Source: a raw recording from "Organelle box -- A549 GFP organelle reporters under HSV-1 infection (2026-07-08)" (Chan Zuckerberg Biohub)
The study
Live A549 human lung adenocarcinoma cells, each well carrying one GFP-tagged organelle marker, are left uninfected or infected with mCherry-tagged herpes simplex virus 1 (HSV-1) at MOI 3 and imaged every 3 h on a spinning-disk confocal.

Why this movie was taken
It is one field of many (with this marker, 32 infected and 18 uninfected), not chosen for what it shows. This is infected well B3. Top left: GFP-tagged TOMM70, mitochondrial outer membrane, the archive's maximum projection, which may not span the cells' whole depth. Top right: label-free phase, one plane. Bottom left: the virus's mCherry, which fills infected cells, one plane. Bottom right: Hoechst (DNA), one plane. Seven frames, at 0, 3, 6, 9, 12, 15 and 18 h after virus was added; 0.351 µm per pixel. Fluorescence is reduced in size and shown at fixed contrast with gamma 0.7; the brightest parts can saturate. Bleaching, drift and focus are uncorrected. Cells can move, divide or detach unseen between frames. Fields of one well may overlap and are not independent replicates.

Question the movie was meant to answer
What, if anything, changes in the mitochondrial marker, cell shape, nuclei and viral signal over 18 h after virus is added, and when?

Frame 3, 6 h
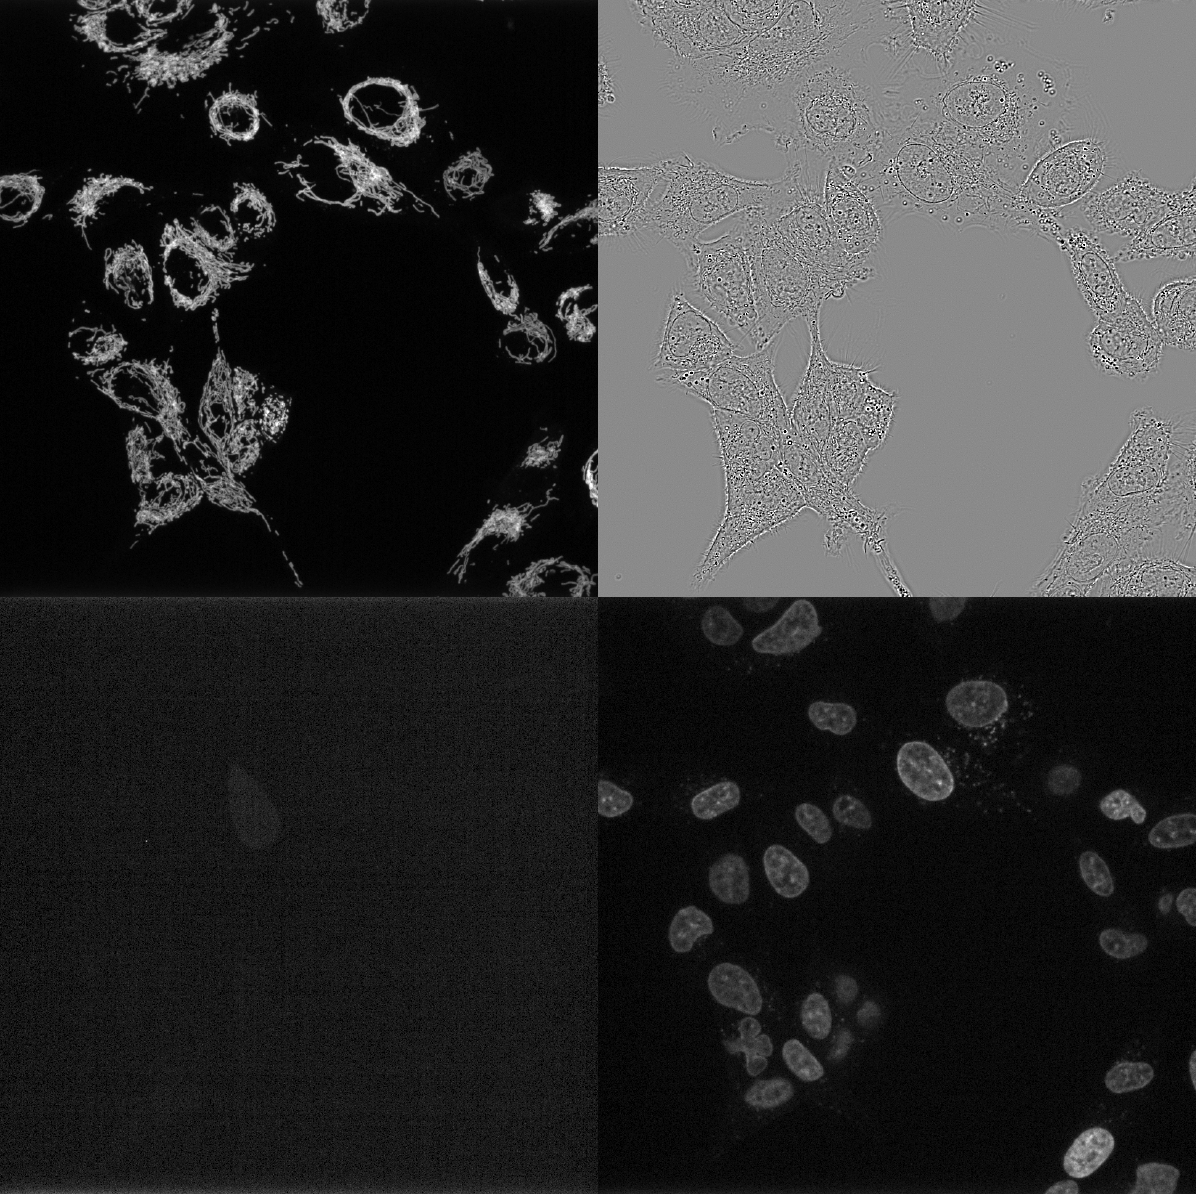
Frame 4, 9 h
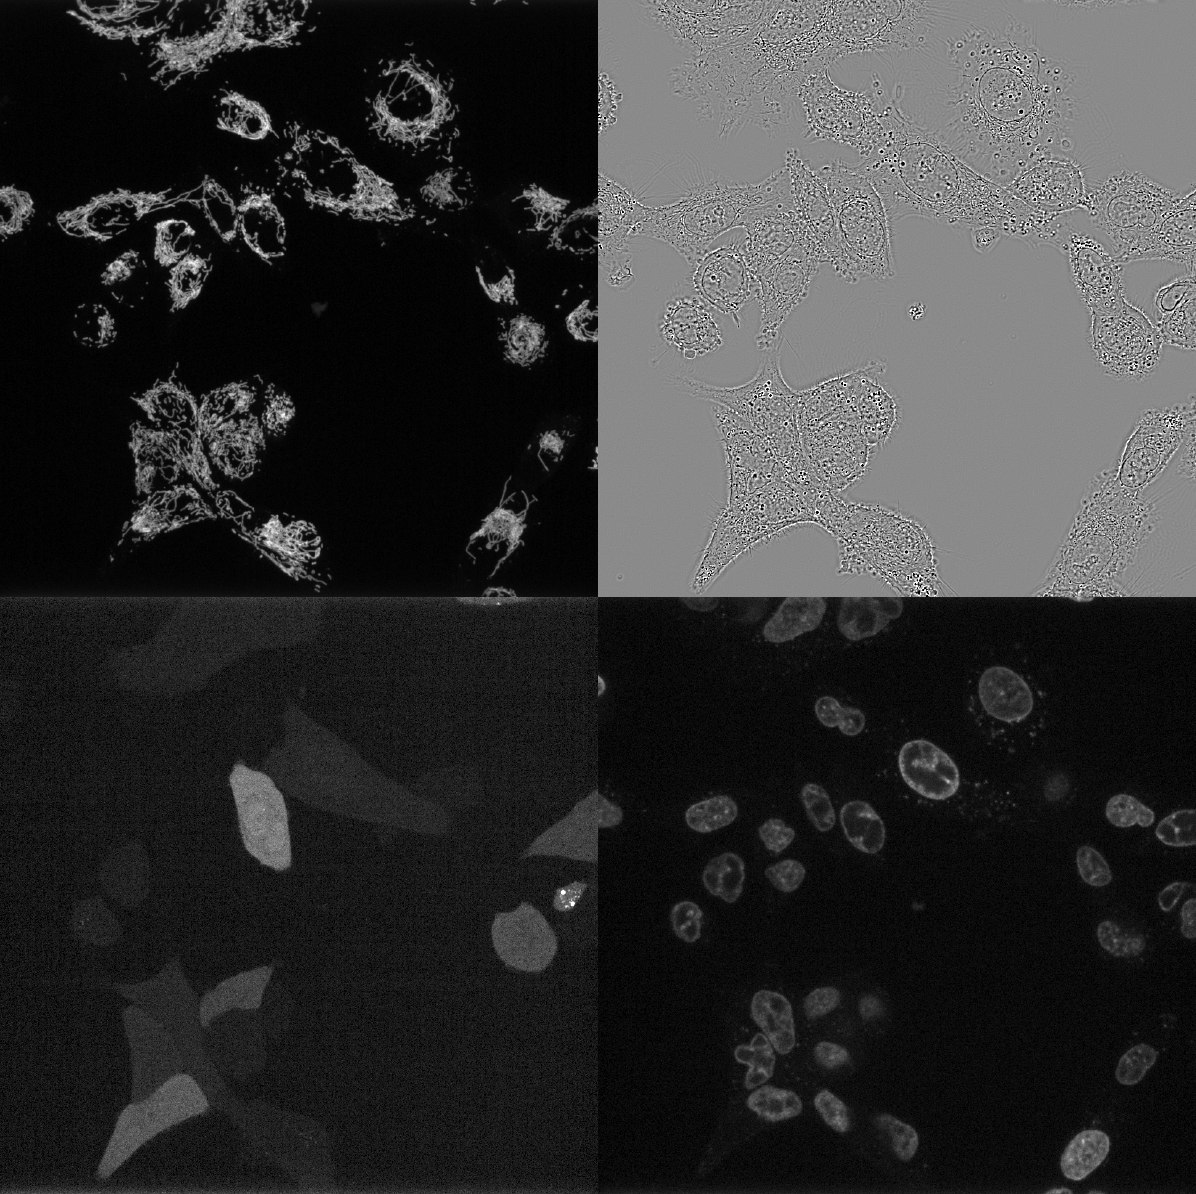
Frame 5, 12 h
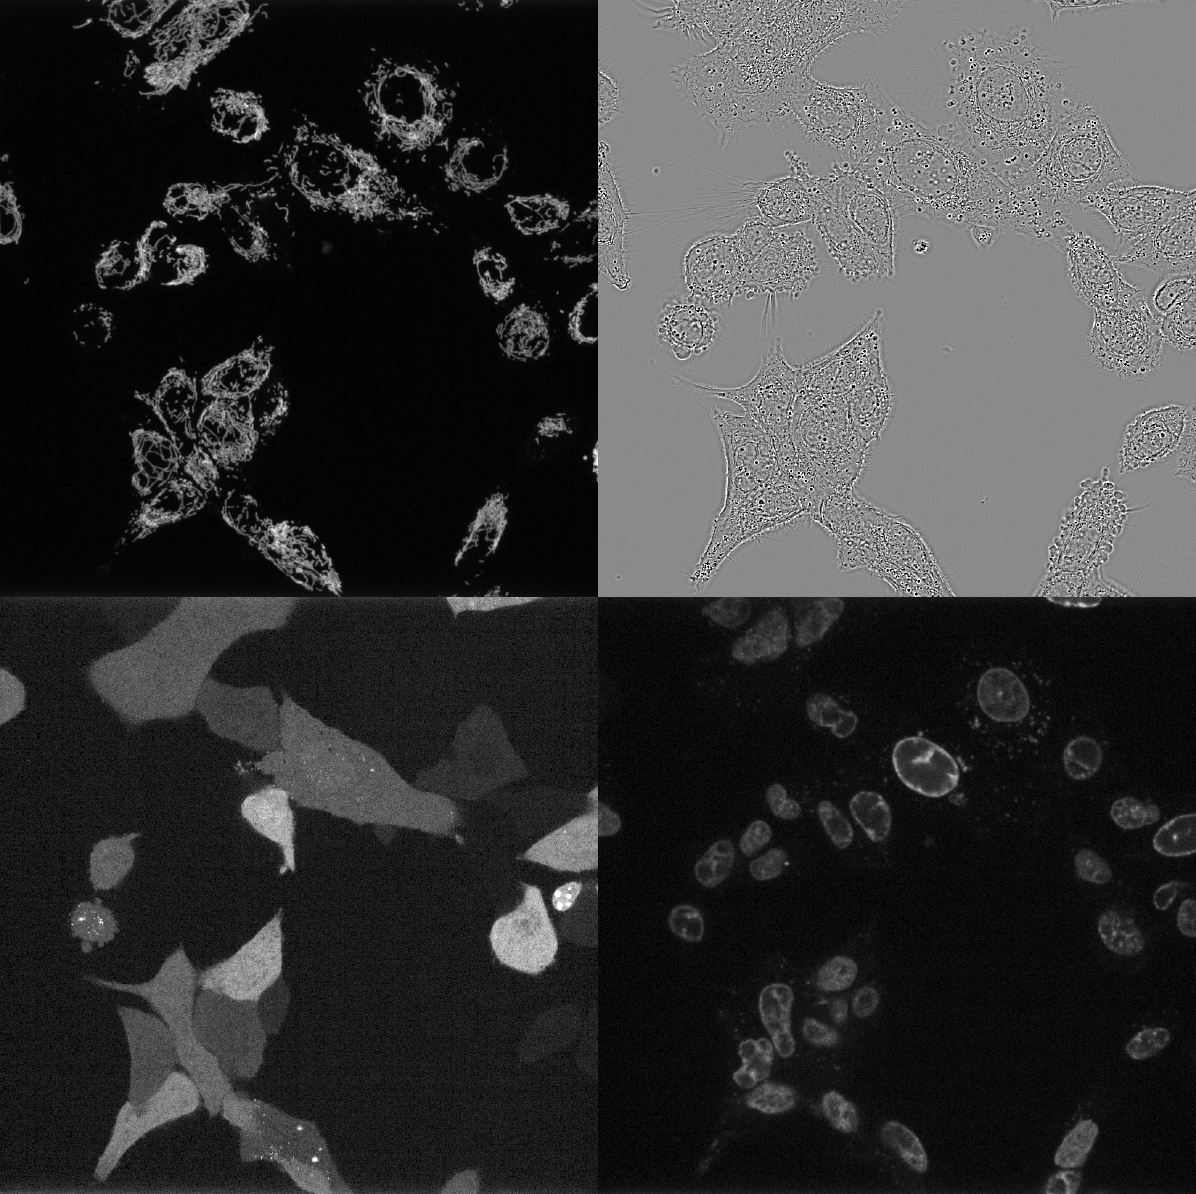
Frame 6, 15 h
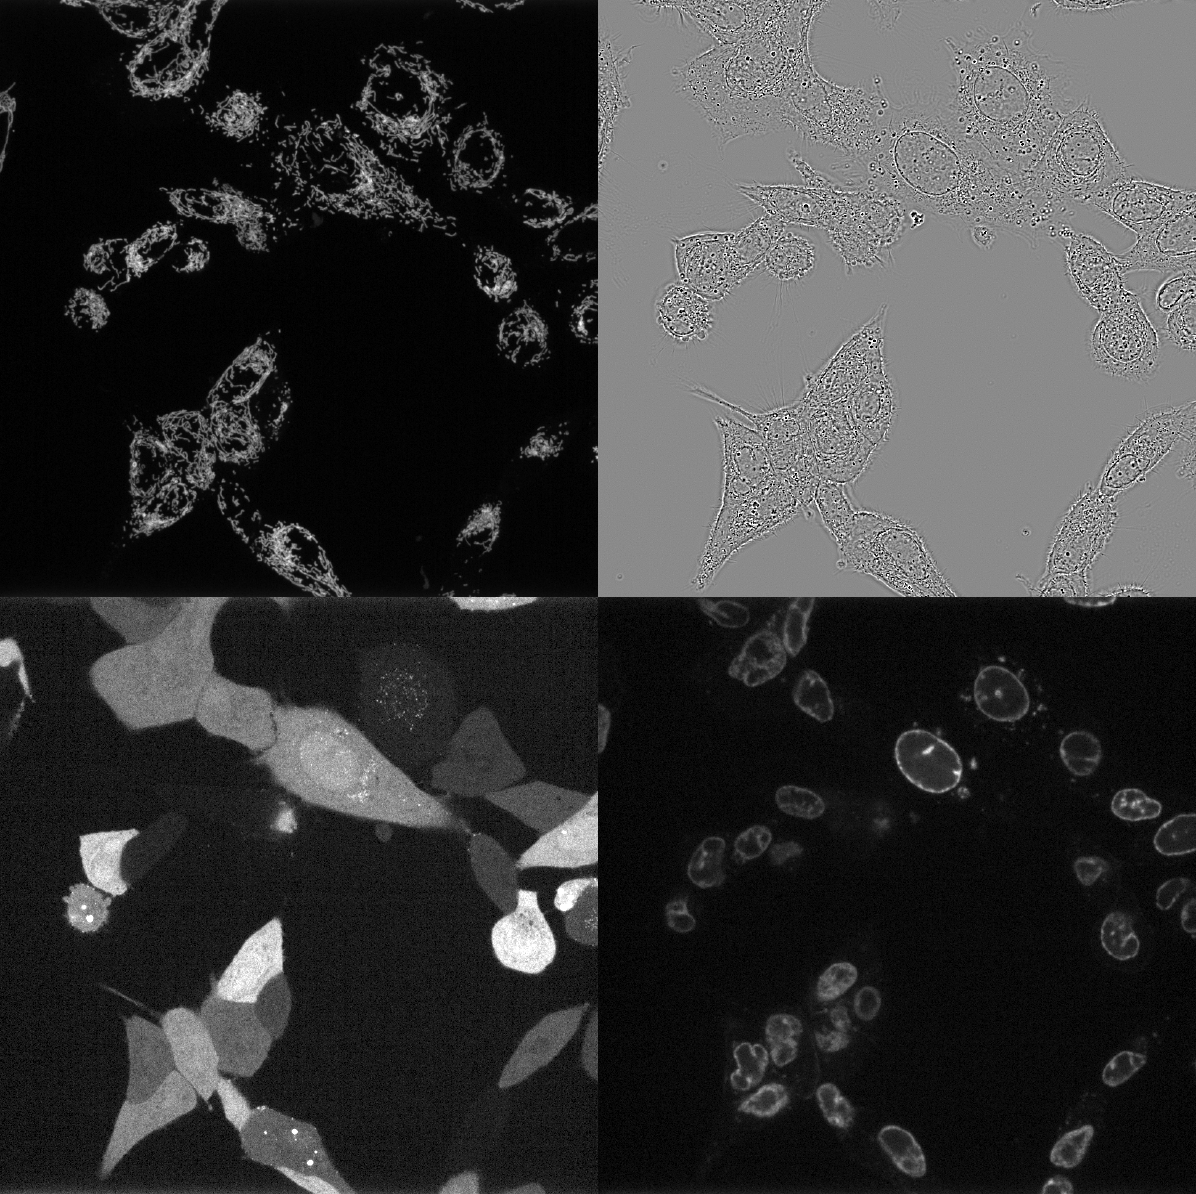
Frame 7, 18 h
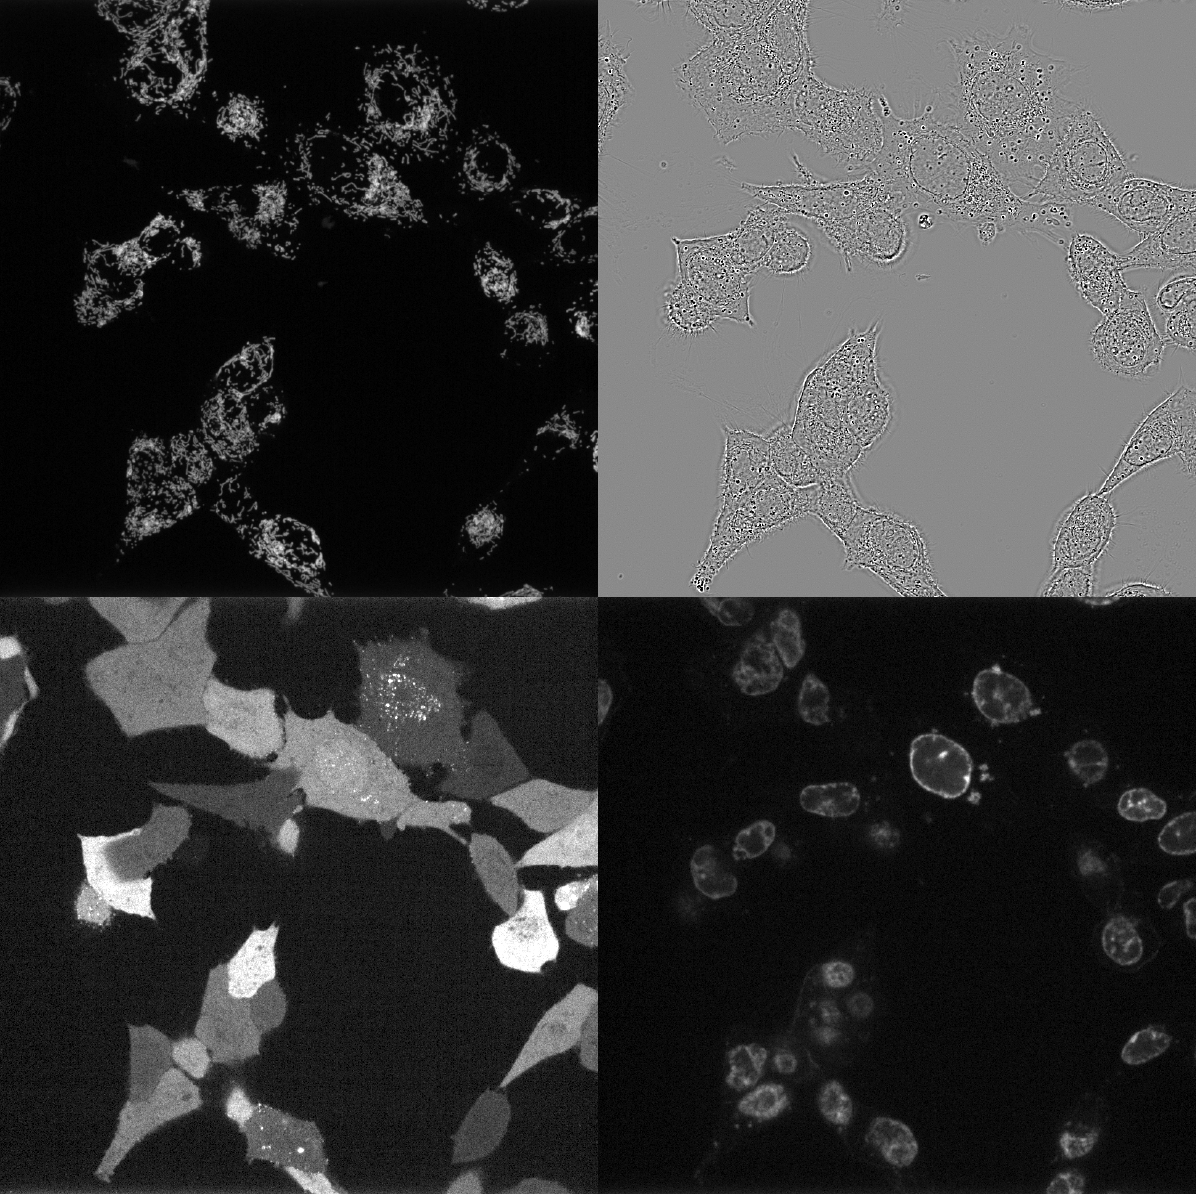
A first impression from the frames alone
MCherry puncta gather over the nucleus of a late, dim cell and grow larger and brighter. Seen: this cell is one of the last to turn positive. At 15 h it has very weak cytoplasmic mCherry but many small puncta, mostly within the nuclear outline. By 18 h the puncta are larger and brighter while the cytoplasm stays dimmer than in most neighbours. Most cells here fill evenly, so this is a different distribution and not just an earlier stage; the first positive cell was smooth when first seen at 6 h. Known: tagged HSV-1 capsid proteins can aggregate in nuclei. Inference: the puncta are viral protein aggregates or assembly sites in or on the nucleus, and a thin, flat cell may reveal what thicker cells hide under diffuse signal. Vesicles lying over the nucleus remain possible.

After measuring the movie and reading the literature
Red viral dots brighten over one nucleus
In one flat herpes-infected cell out of 163 followed, the virus's red label appeared as many small dots over the nucleus and the dots brightened during the next three hours; other infected cells also have dots, but theirs are as often outside the nucleus as over it.

Bounds first. The tests that would decide the cause (z-stack with a nuclear-envelope marker, lysosome and capsid staining, identity of the mCherry-carrying protein) cannot be run here. And the pattern is not general: strict nuclear confinement occurs in 1 of 163 infected tracks, the index cell.

What is seen. A large flat A549 cell shows no puncta until 12 h. At 15 h it has weak diffuse mCherry and many small puncta; by 18 h these are brighter. At 15 h there are 23 puncta in the nuclear core and 5 in the cytoplasm, a 22-fold density difference; at 18 h 29 and 18, 6-fold. Density falls steeply near the nuclear rim at 15 h, and shifting the nuclear outline rarely captures as many puncta. The detector is less sensitive over the nucleus, so it did not create this. Median peak brightness doubles; size barely grows above the optical limit. Individual puncta were not followed.

Are they inside the nucleus? Probably, at about 60%. At 15 h mitochondria and phase granules have the opposite profile. Against it, this contrast almost disappears at 18 h, and mCherry is one plane of uncertain depth. Acid-stable mCherry in vesicles over the nucleus remains the main rival. Uninfected fields have no core puncta in 599 nucleus-frames; this rules out filter artefact but not vesicles, as those cells contain no mCherry.

How far it extends. Puncta of some kind occur in 34 of 163 tracks, in all four infected fields. When first punctate, 16 are denser over the nucleus and 18 around it. The nuclear share later falls in 10 of 15 trackable cells and rises in 4 (p=0.03), but cells first turning punctate at 18 h are mostly ring-dense, so assembly followed by exit is not established. Puncta are not in Hoechst-poor regions, so nothing supports replication compartments.

The idea that flat cells reveal what others hide is partly supported: tracks with core puncta have larger nuclei (p=0.018), and faint spots are undetectable in bright cells. But few dim cells show core puncta, 3 of 53 frames.

The record names no tagged protein and has no paper. Nuclear grains and aggregates of fluorescent HSV-1 VP26, varying with tag, cell type and stage, are established (PMC3432071). What remains new is one live example in A549 cells with an unnamed mCherry product, of low interest until that product is identified.

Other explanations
1) Lysosomes or autophagic vesicles with acid-resistant mCherry above or below a flat nucleus: about 25% for the index cell, higher for the ring-dense cells. For: half the punctate tracks begin ring-dense or even; single plane, optical depth unknown. Against: 22-fold core excess, opposite organelle profile at 15 h. Uninfected movies do NOT exclude it, since they contain no mCherry.
2) Reporter aggregation unrelated to assembly, in the nucleus: about 25%, a part of the 60%. For: mostly even fill. No test here separates it from assembly.
3) Particles from neighbours or inoculum on the cell surface: about 8%. For: puncta on a dim neighbour of a bright cell. Against: would not follow the nuclear outline.
4) Display, bleed-through, noise: <2%. Empty patch 0; 599 control nucleus-frames 0.
Separate question, why only some cells show puncta: flatness and masking may contribute. Tracks with core puncta have larger nuclei (1161 v 905 px, 19 v 144 tracks, p=0.018; nuclear area is only a proxy for flatness and replaces the inflated frame-level p). Recovery of amplitude-50 spots is 98% on background, 38-40% at diffuse 15-60, 2% above 100. Core/ring ratio does not correlate with brightness (rho -0.16, p=0.24) and only 3 of 53 dim cell-frames have 3 or more core puncta, which does not support brightness masking as the whole reason.

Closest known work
PMC3432071 (opened, passages read), the nearest: fluorescent VP26 HSV-1 forms nuclear grains then aggregates, depending on tag, cell type and stage, with cytoplasmic capsids and spread to neighbours. Same: nuclear puncta in some cells, varying between cells. Differs: Vero, HeLa and RPE cells, fixed time points, known capsid tag; here live A549, unnamed mCherry product with nearly even fill. Left as new: only one live single-cell example in A549 at 3 h steps.
PMC5977239 (opened, passages): HSV-2 VP26-mNeonGreen, nuclear signal and cytoplasmic puncta without aggregates; calls nuclear aggregates of tagged HSV-1 VP26 a persistent challenge.
PMC2913958 (opened, passages): VP26 mutant and capsid aggregation; different question.
PMC6570482 (opened, passages): ICP4-YFP diffuse nuclear, then replication-compartment foci, then cytoplasm, in live single cells; different protein.
PMC12716837 (not opened, abstract only): HSV-1 with eYFP-VP26 and gM-mCherry; shows mCherry can be on an envelope protein.

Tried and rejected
General nuclear-first order: rejected as a general claim (16 core v 18 ring of 34 tracks at first puncta). The cell-frame trend I relied on earlier (17 v 6, then 2 v 10) pools repeated cells; at 18 h, 7 of 8 newly punctate tracks start ring-dense, so new cells, not redistribution, could make much of it.
Puncta on mitochondria, phase granules or Hoechst spots: no enrichment (at 18 h on-mitochondria 34% v 27%, p=0.22). Residence in Hoechst-poor areas: not significant. Edge enrichment in the index cell: none, 2 of 8 and 3 of 27.
Technical: a check counted spots outside the cell at 18 h, replaced by a cell mask. A check failed. The positivity cut in a check is too low (uninfected nuclei pass), so its 'positive' counts are unused. Segmentation and 25-px tracking are automatic and unvalidated; broken tracks make 163 a count of tracks, not certainly of cells.
Image processing: mCherry is one plane, so projection did not pile puncta onto the nucleus, but one optical section still mixes some depth. Downsizing limits size estimates; gamma was undone; saturation lowers 18 h values; 3 h steps hide individual puncta, so growth is of the population, not of tracked dots.

